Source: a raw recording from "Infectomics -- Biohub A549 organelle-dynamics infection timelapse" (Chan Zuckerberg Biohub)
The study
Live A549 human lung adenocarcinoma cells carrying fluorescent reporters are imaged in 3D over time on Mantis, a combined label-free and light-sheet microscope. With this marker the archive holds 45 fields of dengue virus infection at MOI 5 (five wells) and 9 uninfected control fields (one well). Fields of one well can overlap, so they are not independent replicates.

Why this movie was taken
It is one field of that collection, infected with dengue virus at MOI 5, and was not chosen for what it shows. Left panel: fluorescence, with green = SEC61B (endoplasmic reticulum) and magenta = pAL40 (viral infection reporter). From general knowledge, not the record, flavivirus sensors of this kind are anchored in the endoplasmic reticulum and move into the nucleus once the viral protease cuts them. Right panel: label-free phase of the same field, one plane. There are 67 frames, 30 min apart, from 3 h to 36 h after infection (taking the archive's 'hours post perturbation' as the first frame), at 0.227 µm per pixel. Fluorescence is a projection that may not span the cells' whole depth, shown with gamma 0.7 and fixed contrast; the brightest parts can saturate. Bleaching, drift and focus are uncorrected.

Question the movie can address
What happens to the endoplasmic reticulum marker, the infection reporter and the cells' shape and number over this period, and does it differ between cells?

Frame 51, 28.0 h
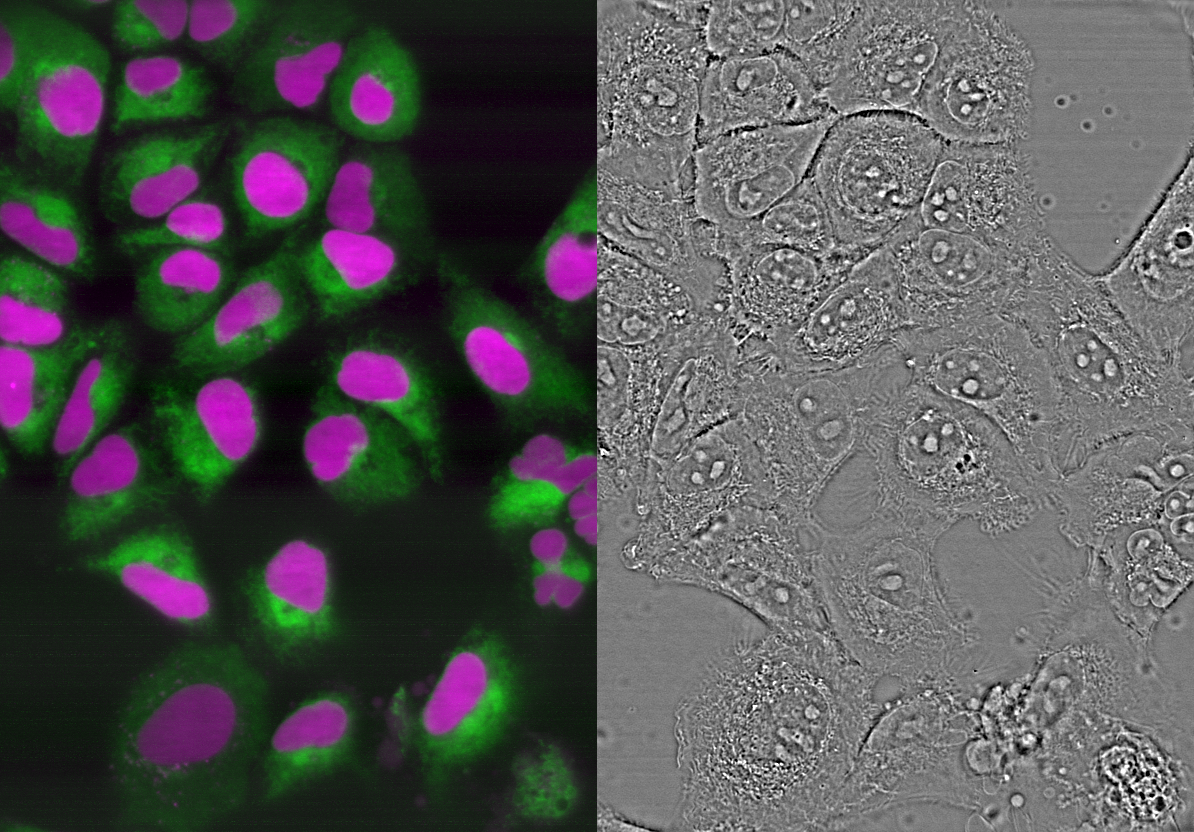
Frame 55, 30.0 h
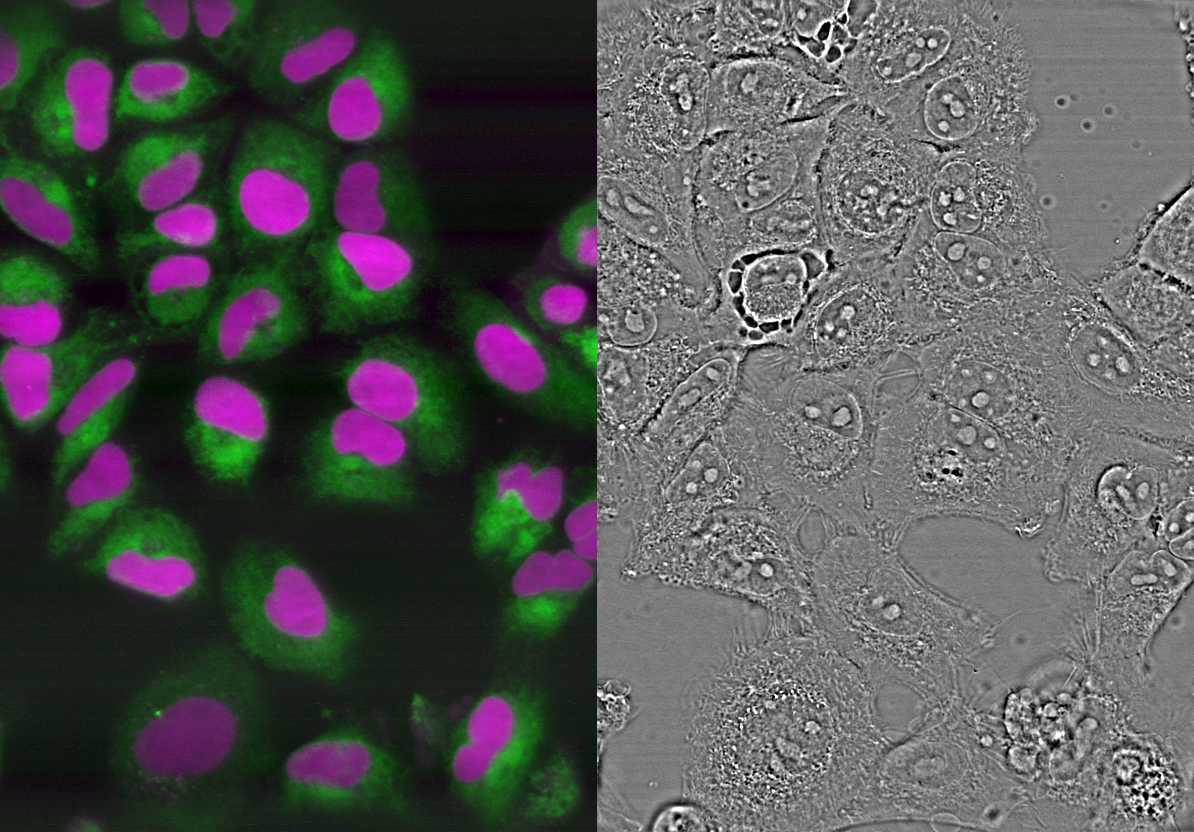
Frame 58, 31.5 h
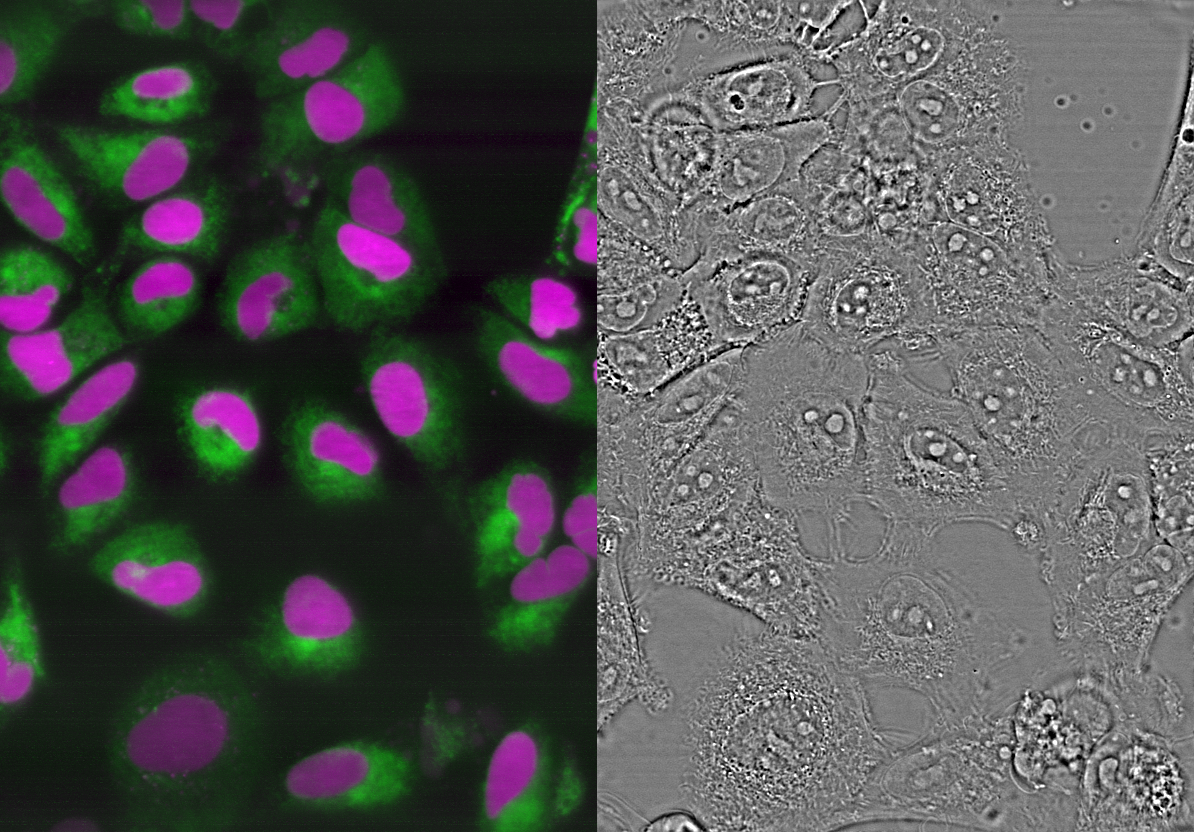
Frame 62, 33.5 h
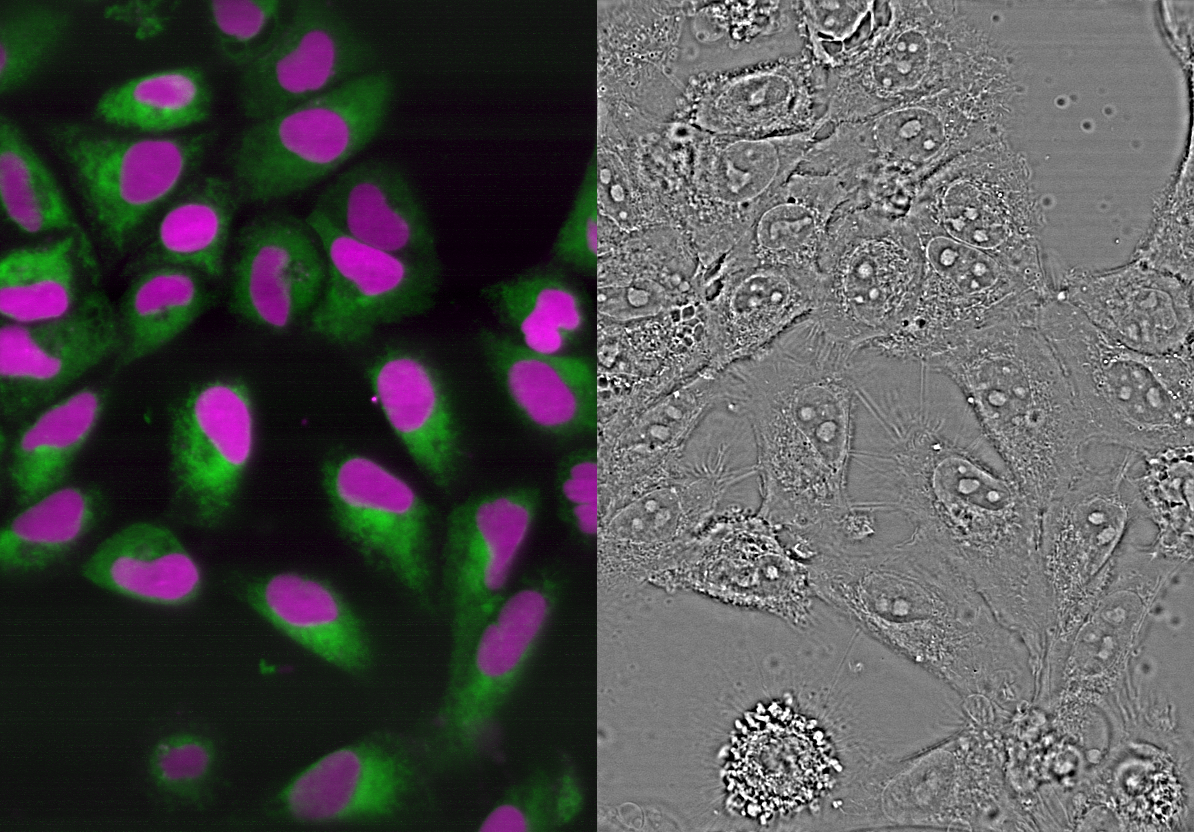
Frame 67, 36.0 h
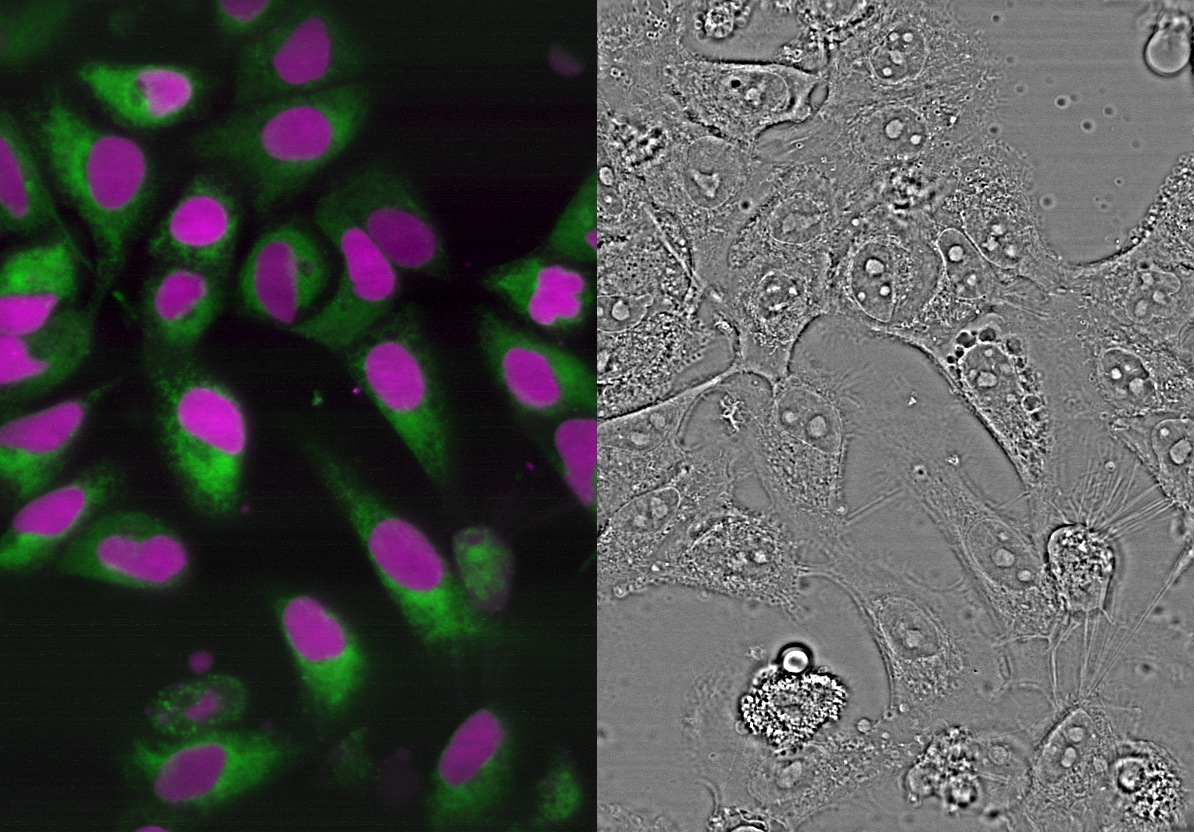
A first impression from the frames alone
Transient rings of clear compartments form around individual cells, only late in infection. Seen: in phase, a beaded ring of clear compartments outlines one cell at a time, then largely resolves in about 1-2.5 h while the enclosed nucleus keeps pAL40. I see no similar ring before about 28 h; the early vacuoles lay inside one cell. Inference: the rings could be fluid pockets opening between cells, peripheral macropinosomes, membrane blebbing, or failed cell-in-cell invasion. Recurrence in separate cells and reversibility suggest a regulated change in adhesion or fluid handling rather than lysis. Crowding, culture age or a focal-plane effect could also explain it.

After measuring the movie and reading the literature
Some dengue-infected cells briefly fill with vacuoles
In three wells given dengue virus, some lung cells late in the film developed a necklace or honeycomb of clear micrometre-sized compartments, apparently inside the cell; in 4 of 14 events followed these vanished and the cell was still alive at the end, while other cells died or could not be followed, and whether the virus causes it is untested.

Not testable here, and needed for the wider claim: whether virus causes the vacuoles, which membrane bounds them, whether they open to the medium, and how often they occur in density-matched controls from more than one well.

Seen. One A549 cell gains a necklace of clear chambers at 28.5 h, a full ring at 29-30 h, and loses it by 31-31.5 h. A second repeats this near 34 h; a third is still forming when the film ends; a fourth carries a slower honeycomb. The fifth listed example, at the top edge, opens into a lasting gap with strands and is probably a separation between cells.

The rings mostly look internal. In cell 1, SEC61B runs through the septa and outside the chambers. Green inside was below 0.9 of the surrounding value in 6 of 10 cells, but 0.92-1.04 in the other 4. The fluorescence is a projection and the phase one plane, so a neighbour's thin cytoplasm could contribute the outer rim, and small vacuoles blur out. Projection cannot easily create matching septa in both channels.

Repeats. Similar cells are plain late in B2 and B3 and scarce in B4, where the first detector does not exceed control. With labels hidden, vacuolated cells were called in 11 of 32 late infected, 3 of 16 early infected and 0 of 24 control tiles; dropping two recognised cells, the gap event and a dying cell leaves 7 of 28. 'Only late' therefore fails: coarse vacuoles occur at 5-11 h and fine ones by about 23 h.

Fate. Of 14 events followed, 4 cleared with the cell intact for the remaining 1-5 h, 1 cleared and died about 6 h later, 1 went directly to a burst corpse, 2 were cut off by the film's end and 6 could not be resolved. A further A4 honeycomb cell also died. Reversal is real in some cells; it is not shown to be the rule.

Inference. A virus-associated cytopathic effect is most likely (about 70%). Nearly all cells are reporter-positive by then, so the field holds no internal control. Dilated reticulum and macropinosomes or endosomes both remain possible.

Prior work. The record has no paper and no mention. The nearest opened source, PMC5342458, already lists dengue as vacuolating, presumably from the reticulum; Zika's vacuoles end in paraptosis-like death. What remains possibly new is the rapid clearing in individual cells. The searches were limited and Monel 2017 could not be opened, so this is a new case of a known kind.

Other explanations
1. Fluid pockets between cells: likely for the top-edge event. For others, SEC61B in septa speaks against, but strands bridging a gap could contain ER, and only one phase plane is shown. About 20-25% as the main cause.
2. Macropinosomes or swollen endosomes: peripheral onset, speed and clearing fit; no fluid-phase marker. About 45% among intracellular origins.
3. Dilated ER (paraptosis-like): literature precedent, and green-rimmed vesicles shed by one dying B2 cell; against, no resolved SEC61B wall. About 40% among intracellular origins.
4. Failed cell-in-cell invasion: no second nucleus in the ring cells viewed. About 3%.
5. Optical halo or focus: unlikely (under 5%) for cell 1, where septa match between phase and fluorescence; less directly excluded for small foam.
6. Culture age, crowding or light: controls filmed as long and looking at least as confluent show none, but density was not measured and there is one control well. About 20-25%.
7. Blebbing or death: bright external knobs occur in infected and control cells and look different, but some honeycomb cells do die.

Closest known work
Nearest opened: PMC5342458 (passages read), a review of cytoplasmic vacuolation. Same: names dengue virus as vacuolating, vacuoles 'presumably from the ER components', mechanism unknown; distinguishes transient from irreversible vacuolation. Differs: in the passages read, pathogen vacuolation is treated as mainly irreversible, and no single-cell dengue time course is given. It cites Zargar 2011 (Vero, dengue-2) and Marianneau 1998, neither opened. Left as possibly new: clearing within 1-3 h in individual cells of a dengue-infected culture, 4 of 14 events with survival to the end of view.
PMC6971992 (passages read): ER-derived vacuoles and paraptosis-like death in Zika, reporting Monel 2017 by time-lapse and electron microscopy. Differs: Zika, ends in death.
PMC9555206 (passages read): Zika, neural progenitors, 217 of 247 virion-positive cells vacuolated by electron microscopy; reversal not shown in the passages read.
PMC8121593 (passages read): dengue-exposed blood monocytes vacuolate at 24 h, TNF-linked; different cells, stained smears.
PMC11581322 (not opened; search opening only): transient vacuolation by BK polyomavirus; unrelated virus, massive entry.
Monel 2017 itself could not be opened (an id recalled from memory was not in the open collection).

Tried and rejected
Detector 1 (round dark blobs) missed cell 1's elongated chambers. Clustered blobs per frame at frames 49-56: B2 7.2, B3 4.8, A4 0.9, B4 0.2, controls 0.6 and 0; so B4 is not above control and A4 is only marginally so in that bin (2.5 in frames 57-64). Early A4 and B4 bins (0.8-1.1) are non-zero from coarse vacuoles.
Detector 2 (looser) found the rings but also the dark rims of mitotic and dying cells, in controls too (a control bin reaches 39.6 early). Members per frame, first to last bin: A4 22 to 88, B2 20 to 146, B3 12 to 125, B4 10 to 35; controls 14 to 16 and 24 to 10. The rise is partly cell death, so it is not used as evidence of vacuoles.
Small groups of clear vacuoles also appear early in control tiles of detector 1 (control 0000 f11, f2; control 1001 f16), fewer and not honeycombed.
The inside/rim ratio is 0.92-1.04 in 4 of 10 cells; small vacuoles blurred by projection could explain this, but it does not support exclusion of ER there.
No significance test is claimed: tiles and fields are not independent and there is one control well. Scoring was by one observer with imperfect blinding; fates were followed in fixed crop windows, so moving cells were lost.

